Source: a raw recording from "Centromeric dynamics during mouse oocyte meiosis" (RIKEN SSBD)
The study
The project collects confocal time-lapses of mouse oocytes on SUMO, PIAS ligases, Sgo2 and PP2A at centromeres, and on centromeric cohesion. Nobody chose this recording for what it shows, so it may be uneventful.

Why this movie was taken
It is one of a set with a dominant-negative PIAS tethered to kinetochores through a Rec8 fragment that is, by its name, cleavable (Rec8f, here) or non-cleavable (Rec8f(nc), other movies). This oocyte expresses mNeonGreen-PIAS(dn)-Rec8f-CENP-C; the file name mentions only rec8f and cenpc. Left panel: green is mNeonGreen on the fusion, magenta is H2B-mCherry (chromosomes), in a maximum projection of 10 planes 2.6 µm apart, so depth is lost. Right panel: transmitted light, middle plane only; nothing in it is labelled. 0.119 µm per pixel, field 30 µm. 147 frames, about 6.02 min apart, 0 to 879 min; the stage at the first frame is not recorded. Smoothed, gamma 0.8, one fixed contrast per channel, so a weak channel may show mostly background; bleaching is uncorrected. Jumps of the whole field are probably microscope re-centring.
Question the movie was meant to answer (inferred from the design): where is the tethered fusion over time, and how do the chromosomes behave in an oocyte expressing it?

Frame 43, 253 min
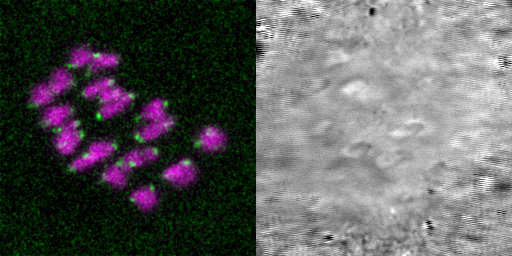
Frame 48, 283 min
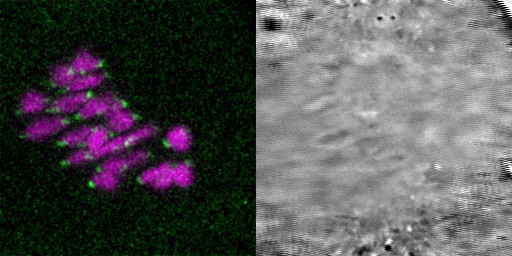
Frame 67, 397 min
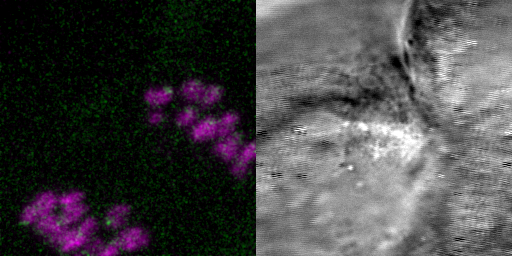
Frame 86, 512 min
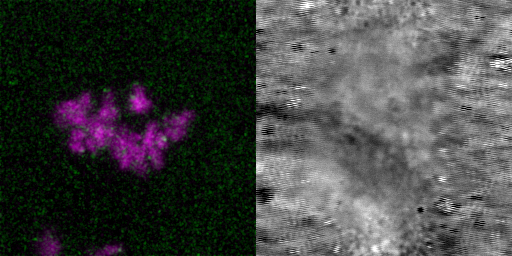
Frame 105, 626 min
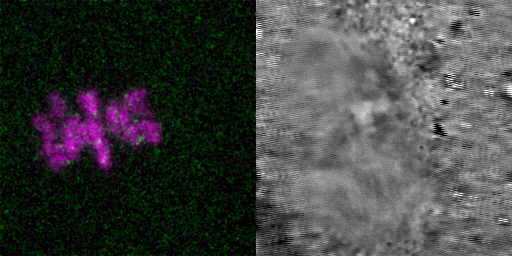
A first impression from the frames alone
Centromeric fusion outlasts anaphase I and looks stronger after it than just before. Frames: mNeonGreen foci are weak by 373 min and dip at 397 min, yet are distinct on the compact chromosome mass at 421 and 452 min. Established: separase cleaves Rec8 at anaphase I, and here homologues did separate. By construct name, cutting should free the mNeonGreen-PIAS part. Inference: the linker may be cut poorly at centromeres (for example kept unphosphorylated by Sgo2-PP2A), or uncut fusion may reload once separase is off. A recovery after the dip would fit reloading better than simple survival. Crowding in the projection could raise apparent intensity, and the earlier notes report foci after anaphase in a non-cleavable oocyte too, so this alone does not show linker failure.

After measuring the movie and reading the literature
Kinetochore fusion remains visible after the first division
In 4 of 4 mouse oocytes a fluorescent protein tethered to kinetochores by a supposedly cuttable linker was still visible after the first division, and in 3 of 4 it fell about 1.6- to 2.2-fold relative to chromosome signal when the bunched chromosomes spread again; whether the linker was cut could not be tested.

What could not be tested comes first. There is no tag on the CENP-C side, no raw z-stack, and among the opened movies no in-focus, egg-side non-cleavable oocyte. So nothing here can say whether the Rec8 linker was cut.

What is seen: distinct green foci remain on the compact chromosome mass at frames 70-78. Foci after anaphase occur in 4 of 4 cleavable oocytes and 2 of 2 non-cleavable ones. Relative to H2B, focal signal in this movie runs 5.7% before anaphase, 4.9% during it, 7.1% in the compact mass and 3.2% after spreading. The brightest foci only regain their earlier height, and most of the absolute dip is the departure of half the chromosomes.

Much weakens the 'dip then recovery'. Total green per H2B does not dip in this movie (13.5 to 13.0) or in L29 (17.0 to 17.5). Dimming the compact frames artificially lowers focal/H2B from 7.1 to 5.3. L58 shows no recovery, and non-cleavable, defocused L14 dips too. Exceeding the pre-anaphase level is seen in 1 of 4 cleavable oocytes. Projection and 2.6 µm plane spacing could therefore have made much of it.

The fall on spreading is better supported: 3 of 4 cleavable oocytes, with total green per H2B falling 1.9- to 2.4-fold. Simulated dimming and blur leave total green per H2B almost unchanged, and simulated crowding does not create the foci. Blur alone could mimic the fall in foci, though not in total. In L29 the fall appears only per H2B; its absolute focal signal is flat. Non-cleavable L10 falls too (9.4 to 6.3), but transmitted light puts that set in the polar body, so it is weak support that cutting is not needed.

My reading, inferred: some fusion survives or reloads at anaphase I and is reduced on entering prometaphase II, about 0.4 that this is real binding rather than optics. Poor cutting under Sgo2-PP2A protection and reloading after separase is shut off both remain open.

The nearest paper opened is PMC12017502, with Rec8 sensors on histones. PMC8629431 argues that centromeric Rec8 is cut in meiosis I. What is left is a kinetochore-tethered Rec8 fusion still visible after anaphase I. The probable source, Ding et al. 2018, cited in PMC12436617, was not readable, and its Fig. 4 may already plot this. I score it low: it informs mainly about the tool.

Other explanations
1. Optics (depth, brightness, axial sampling): about 0.4 as main cause of the dip and recovery. For: dimming to 0.6 lowers focal/H2B to 5.3; defocused L14 dips; total green barely dips. Against as cause of the later fall: total green/H2B halves, unlike in simulated dimming or blur.
2. Crowding in the projection: about 0.1 as cause of the foci; simulation fails to make them. Accepted as possible cause of the haze.
3. Poor cutting through Sgo2-PP2A: about 0.2 as contributor, untested. Main's small per-H2B loss fits; L29 and L53 lose 40-50% in focal measure but little in total green.
4. Complete cutting then reloading: about 0.15. Foci never reach zero in the in-focus cleavable sets.
5. Freed PIAS binding chromatin without CENP-C: about 0.1, untested.
Rivals overlap and do not sum to one.

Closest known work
Nearest opened: PMC12017502 (passages): live Rec8 and Scc1 separase sensors on H2B in mouse oocytes. Same: Rec8 fragment cut in live oocytes. Differs: on nucleosomes, not kinetochores; no PIAS. Left as new: only that a kinetochore-tethered Rec8 fusion is still visible after anaphase I and falls at prometaphase II, which the unread source paper may already show.
PMC12436617 (passages): Scc1 sensor and separase re-inhibition after anaphase I; cites Ding 2018 for SUMO/PIAS.
PMC8629431 (passages): argues centromeric Rec8 is cut in meiosis I while pericentromeric Rec8 is protected; endogenous Rec8.
PMC9656630 (passages): review; Rec8 sensor cutting needs S482 phosphorylation dependent on Aurora B/C.
PMC8013787 (passages): images CenpC and Sgol2 from GVBD to metaphase II; no CENP-C intensity course in the passages read.
PMC2652116 (abstract only): centromere proteins leave and reload between divisions in male mouse meiosis.

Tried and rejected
First script gave no output; rewritten as a check. Foci count rejected (merging). Total green rejected as main measure for haze, but reported because it opposes the dip. Unthresholded focal/H2B checked: same pattern (main 5.5, 4.6, 7.2, 3.5), so not a threshold effect alone. L10 rejected as an egg-side control: set lies in the polar body. L58 follows the polar-body set until about frame 86. L14 out of focus or at the edge after anaphase to about frame 105. Non-cleavable L2 and L7 not opened (limit of five). Searches for a kinetochore-tethered Rec8 sensor found none.

